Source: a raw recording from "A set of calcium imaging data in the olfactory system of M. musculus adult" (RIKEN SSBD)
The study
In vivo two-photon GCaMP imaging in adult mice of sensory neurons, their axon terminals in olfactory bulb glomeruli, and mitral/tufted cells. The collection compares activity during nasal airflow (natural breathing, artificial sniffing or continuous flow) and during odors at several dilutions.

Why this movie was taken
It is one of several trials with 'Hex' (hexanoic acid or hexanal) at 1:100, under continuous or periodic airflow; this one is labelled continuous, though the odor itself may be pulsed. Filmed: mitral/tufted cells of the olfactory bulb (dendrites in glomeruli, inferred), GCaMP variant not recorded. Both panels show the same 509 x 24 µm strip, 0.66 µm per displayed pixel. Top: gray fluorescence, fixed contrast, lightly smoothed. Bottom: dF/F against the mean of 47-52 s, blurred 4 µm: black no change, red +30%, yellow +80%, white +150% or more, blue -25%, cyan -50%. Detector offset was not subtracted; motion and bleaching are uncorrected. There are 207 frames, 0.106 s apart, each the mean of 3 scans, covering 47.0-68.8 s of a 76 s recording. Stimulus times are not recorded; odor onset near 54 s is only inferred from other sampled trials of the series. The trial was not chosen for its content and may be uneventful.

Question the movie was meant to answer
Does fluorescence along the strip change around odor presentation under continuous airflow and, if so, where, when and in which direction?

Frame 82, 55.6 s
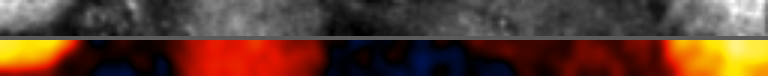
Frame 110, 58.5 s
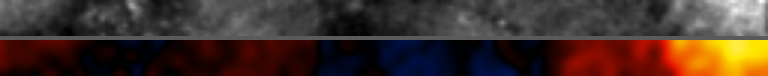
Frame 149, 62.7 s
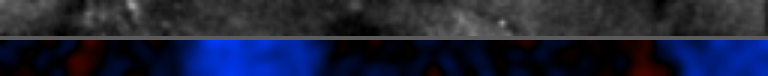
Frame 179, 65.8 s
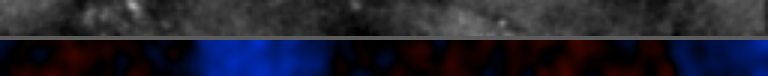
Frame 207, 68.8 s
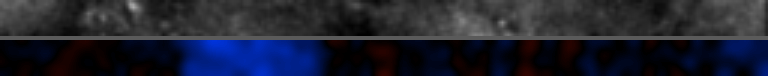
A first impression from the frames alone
Depth of post-response suppression does not follow strength of preceding excitation. Seen: the domain before the central gap had late pulses of only about +30-35%, yet fell deepest (22-23% below baseline at 61.7 s) and stayed 13-14% below at 68.8 s. The first end domain still pulsed to about +85-90% but fell only to 12-13% below and nearly recovered. The opposite end domain, one of the strongest early responders, settled near baseline. Established: calcium-dependent afterhyperpolarization should grow with recent activity in comparable cells. Inference: a purely activity-dependent afterhyperpolarization, or bleaching in proportion to emitted light, predicts a different ranking. Glomerulus-specific inhibition, adapted sensory input, or different tonic activity to lose fits better. The central-side pulses already had troughs at baseline, so the suppression may build underneath the excitation and be unmasked when pulses stop.

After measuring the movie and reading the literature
After an odor, one glomerulus stays quiet
In four of four trials of one strip, the patch of olfactory bulb output dendrites that dims most after an odor is not the one the odor excited most, and in two of two trials with pulsed air this patch also loses more than 80% of its normal flicker to each air pulse, partly because it is dimmer, while the patches beside it keep theirs.

What is not tested comes first: the cause. Only output dendrites were filmed, in one strip, without a no-odor trial, sensory-terminal imaging or a block of inhibition.

The strip crosses several domains that look like glomeruli. The first reader noticed that the domain before the central gap (B) becomes darkest after the odor although the right end domain (C) was excited far more. This is real. In the main movie B sits 20.6% below baseline just after the odor and 13.2% at the end, against 10.8% and 4.1% for C and under 3% for A; C's integrated response exceeds twice B's. The depth order holds in four of four movies. Matched resting brightness, a stable image and B's return by the paired trial argue against offset, motion and bleaching. Yet columns with stronger responses do tend to fall deeper in several comparisons, so the mismatch concerns domains only.

The two periodic-airflow movies say more. There each air pulse makes several domains flicker before any odor. With odor, B bursts, then sinks below baseline about four seconds before the odor ends while C and D still pulse. The suppression therefore builds under the odor, as the reader guessed. Afterwards B's flicker is 0.15 and 0.19 of normal, and is more than halved in 30 of 30 patches in both movies; neighbours M and Mt keep theirs (0 of 30 and 0 of 14). Averaging or a frequency change cannot produce this. Dimming explains much of it: scaled to background-corrected brightness, B retains 0.39 and 0.44. C's smaller loss vanishes with that scaling, so B is the only example.

B ends at nearly the same level in all four trials, though it began about 30% brighter with periodic air. This suggests loss of whatever ongoing drive existed. A and D, odor-excited but weakly air-driven, lose little; M and Mt, air-driven without sustained excitation, also lose little. Both ingredients may be needed, but that rests on six domains.

I favour adapted sensory input or reduced excitatory drive. Long inhibition remains open, and so does an afterhyperpolarization set off by B's early burst, which was similar in size under both airflows. Indicator nonlinearity may exaggerate the flicker loss.

Nearest in print is PMC13066794, which reports post-odor suppression of excited glomeruli in these dendrites. Reduced glutamate as a cause (PMC8059884), dependence on ongoing activity (PMC6597857) and partly air-driven basal activity (PMC13116878) are also known. What remains is one domain's weakened response to air after odor. The likely source paper, Iwata et al. 2017, could not be opened. The decisive test is to pulse clean air before and after odor while imaging terminals and dendrites of the same glomerulus.

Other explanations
Intraglomerular or lateral inhibition lasting seconds (about 30%): fits sharp borders and onset during the odor; long for inhibition, but nothing here excludes it.
Activity-dependent afterhyperpolarization or other intrinsic adaptation in B (about 15%): for it, B's early burst is similar in absolute gray in both conditions (+.23-.26 continuous, +.21-.26 periodic) and precedes the fall. Against, B falls more than C after less total excitation, and B's fall is larger in periodic trials (.14 against .09 gray) with less integrated dF/F. That integral already contains the negative component, so it is a weak test.
Odorant inhibition of, or residual odor on, sensory neurons (about 4% alone): fits suppression during odor, not the strong early burst.
Bleaching, drift, focus, offset (about 1%): see checks.

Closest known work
NEAREST, opened: PMC13066794 (passages read): two-photon imaging of mitral/tufted dendrites; glomeruli excited by odor are suppressed after offset for seconds; authors argue adaptation of sensory neurons alone is insufficient. Same: post-odor suppression by glomerulus. Left as new: in B, air-pulse flicker falls beyond dimming, and the fall starts during odor; in passages read I saw no airflow test.
PMC8059884 (passages read): suppression of M/T calcium nearly always accompanies reduced glutamate, attributed to OSN adaptation, receptor inhibition or less external tufted drive. Same mechanism class; no post-odor airflow test in passages read.
PMC6597857 (passages read): suppression is visible only when ongoing activity is high. Same dependence on what there is to lose.
PMC13116878 (passages read): basal glomerular activity is heterogeneous, partly airflow-driven, permits graded decreases.
PMC4585128 (passages read): habituation after 30 s odor is mainly peripheral; longer exposure, tests odor not air.
PMC4672005 (passages read): sniff-by-sniff M/T adaptation. PMC7378796: sniff-locking without odor. PMC3027679, PMC3610170: nothing on this point in passages found. PMC8474650: search opening only; bulb contributes to adaptation, which speaks against a purely peripheral account.

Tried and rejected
Brightness or offset as cause of the ranking: F0 matched within 5% in the main movie. Bleaching, drift: see checks. Cancelling phases from averaging, or a frequency shift, as cause of lost flicker: rejected by 30 of 30 small patches, free frequency and broadband SD. C as a second case of lost airflow locking: withdrawn, its loss is proportional to dimming. 'Excitation never predicts depth': columnwise correlations are not zero. 'Airflow modulation alone predicts depth': rho only -0.44/-0.50, and air-locked M and Mt dim little. B recovery in periodic trials: fit unconstrained; continuous tau 15-18 s is extrapolated. Mt loses flicker during odor (about .053 to .017) but regains it after offset, a different phenomenon. Last literature search refused as over the limit.

